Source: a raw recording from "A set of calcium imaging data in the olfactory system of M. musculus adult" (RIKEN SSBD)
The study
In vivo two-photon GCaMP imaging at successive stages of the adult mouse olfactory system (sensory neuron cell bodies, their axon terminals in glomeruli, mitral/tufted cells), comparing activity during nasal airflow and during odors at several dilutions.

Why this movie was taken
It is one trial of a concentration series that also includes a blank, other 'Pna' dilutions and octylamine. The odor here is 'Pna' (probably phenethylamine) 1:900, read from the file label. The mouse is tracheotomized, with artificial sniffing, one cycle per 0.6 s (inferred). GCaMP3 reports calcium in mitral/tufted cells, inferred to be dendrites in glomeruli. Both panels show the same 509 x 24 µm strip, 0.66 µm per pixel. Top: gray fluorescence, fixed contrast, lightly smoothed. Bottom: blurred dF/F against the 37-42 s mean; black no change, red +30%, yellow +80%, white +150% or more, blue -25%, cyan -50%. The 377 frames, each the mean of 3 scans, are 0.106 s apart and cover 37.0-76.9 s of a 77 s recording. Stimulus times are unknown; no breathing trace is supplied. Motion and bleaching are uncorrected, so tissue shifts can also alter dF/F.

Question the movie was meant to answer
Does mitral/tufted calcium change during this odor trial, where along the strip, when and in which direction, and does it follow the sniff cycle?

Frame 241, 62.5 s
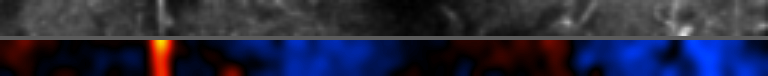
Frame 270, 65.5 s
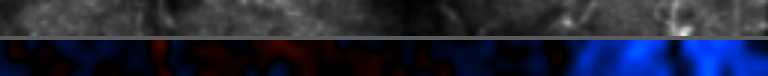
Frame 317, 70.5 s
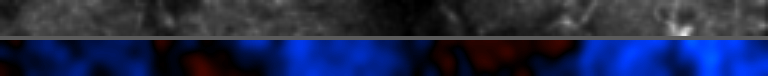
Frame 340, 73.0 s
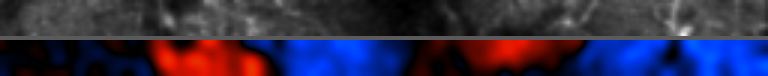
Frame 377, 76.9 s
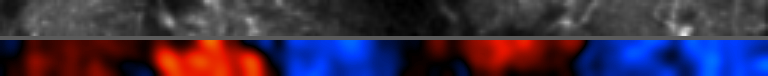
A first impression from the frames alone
A glomerulus nearly silent to odor rises after airflow stops, with the size of the rise following the earlier dose. Seen: the near half stays near its mean during odor, then climbs from about 70.5 s to 22% by 73.0 s and about 30% at the end. It begins in three patches and then fills in, with a sharp border against the margin, which falls about 19%. From the notes, the rise near 73 s was about 1% in the blank, 14% at 1:2700, 20% here and 60% at 1:100. Inference: odor leaves a hidden change (residual ligand, slow excitation or altered interneuron state) that airflow masks until it stops. Airflow loss alone raises the dim tufts in the blank too, but hardly this unit. Trial order could mimic dose dependence.

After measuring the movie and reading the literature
Glomerulus brightens after airflow apparently stops
One glomerulus in one mouse's olfactory bulb brightens within seconds after rhythmic nasal airflow appears to stop, even without odor, and in three odor trials it did so sooner and more strongly the more odor had been given, but those trials also ran from strongest to weakest, so dose and trial order cannot be told apart.

What cannot be tested comes first: the three Pna trials run from strong to weak, one per dose in one mouse, with one blank, so dose and order are the same ranking. The airflow stop is inferred and sensory input was not imaged.

Seen: at about 70.1 s the sniff-locked modulation of the neighboring unit ends and that unit falls, in 5 of 5 movies. The near half of the middle region, almost flat in mean during Pna, then rises and stays up in 4 of 5 movies, the blank included. In the main movie it reaches 20.5% at 73.0 s and 22.3% at 75-77 s in panel units, about twenty times the cycle-to-cycle variation, with a sharp border and shifts of at most 0.25 px. It survives keeping the display gamma and taking per-pixel medians, and the excerpt is continuous with no duplicate frames, so processing did not make it. The excerpt ends at 76.9 s, so its duration is unknown.

The first reader's values at 73 s hold, but that time point flatters the contrast. From its pre-stop level the blank rises 0.21 by 75-77 s, against 0.34, 0.40 and 0.97 for 1:2700, 1:900 and 1:100, and is later (half-time 74.0 against 71.2-71.9 s). So the stop alone is enough for a rise; the Pna trials are earlier and larger, 3 of 3.

Evidence that odor in the same trial contributes: its sniff modulation falls in 4 of 4 odor trials and not in the blank, octylamine lifts it at about 61 s while sniffing continues, and the dim unit's rise is not dose ranked. Evidence against, or weakening it: pre-odor modulation already follows trial order, as carry-over would give; the climb before the stop is seen in 1 of 3 Pna trials and is only about two standard errors; the left unit's late rise is ranked too, so the effect is not private to this unit; the blank's modulation also drifts down after 62.5 s; and the neighbor falls less in the blank, which suits simple release from lateral inhibition, although its fall does not scale with the rise among Pna trials.

I accept a rise linked to the apparent airflow stop. The hidden odor trace is an even bet, and its mechanism is untested. OFF responses (PMC3578271) and dose-recruited slow drive (PMC8059884) are known; a rise at airflow stop ranked with earlier dose was not found in ten searches. The probable source paper could not be read. Randomized doses with repeated blanks, and imaging of sensory terminals, would decide.

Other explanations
Trial order or carry-over from earlier trials (about 40% as main cause of the ranking). File numbers: 12 blank, 14 octylamine, 18, 20, 21 Pna descending (order inferred from numbers). For: pre-odor sniff modulation 0.035 (14), 0.043 (18), 0.054 (20), 0.058 (21), blank 0.063, SE 0.002-0.003, while the margin stays 0.106-0.120. Against: in 18 the slow baseline is flat before odor (-0.17±0.11 %/s). Not testable without reordered trials.
Residual ligand in stagnant air (about 25% contribution). For: ranking, delay, late octylamine rise. Against: the blank rises; the mean barely responds during odor flow. Sensory terminals not imaged.
Release from lateral inhibition by the margin (about 25% as sole cause). For: opposite sign, same moment, sharp border; the margin falls less in the blank (-0.27) than in Pna trials (-0.42, -0.39, -0.49), which matches the blank's smaller rise. Against: within Pna trials the fall hardly changes while the rise goes 0.34, 0.40, 0.97.
Spontaneous variation between trials (about 20% for the ranking). n=1 each; cannot be excluded.
Motion, focus or display (<5%). Shifts <=0.25 px by a control that recovered known shifts; no duplicate frames; saturation <0.05%. Small axial shift not wholly excluded.

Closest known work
Nearest opened: PMC3578271 (passages): juxtaglomerular cells, and 2% of 91 responding glomerular regions, give OFF responses at odor offset, with latency following stimulus length. Same: excitation after a stimulus ends. Differs: odor offset, not airflow stop. Left as new: a sustained rise at the apparent airflow stop about 8 s after odor, ranked with dose in three trials confounded with order.
PMC8059884 (opened in passages): higher concentration recruits slowly increasing glutamate drive in weakly responsive glomeruli; some responses outlast odor. Differs: inhalation continues. It could explain the odor-linked part.
PMC13116878 (opened in passages): nostril plugging lowers basal glomerular ratios at 40-80 min, the opposite direction to this unit; cites airflow responses in M/T dendrites of 80% of glomeruli. Differs: minutes, no odor history.
PMC5719977 (opened in passages): mitral responses depend on odor background. Differs: mixtures, no airflow stop.
PMC11908152 (opened in passages): concentration-dependent excitation and suppression of M/T glomeruli. Differs: nothing on airflow stop in passages read.
PMC3027679 (not opened; search opening only): nasal flow rate reshapes odor responses in rat.

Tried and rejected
First registration control failed, its shifts disregarded; repeated with one that works. Display and averaging: rise persists with gamma kept (0.16 blank, 0.26, 0.30, 0.70) and as a per-pixel median (0.21, 0.34, 0.38, 0.87), so 3-scan averaging, gamma or a few bright pixels did not make it. Absolute brightness across movies dropped, since scaling may differ. Spreading from three patches: half-times do not separate. 'Hardly rises in the blank': rejected, 0.21. Effect unique to this unit: rejected, the left unit's late rise ranks with dose too. Misalignment up to 2.5 px: aligned and smaller ROIs keep the ranking.

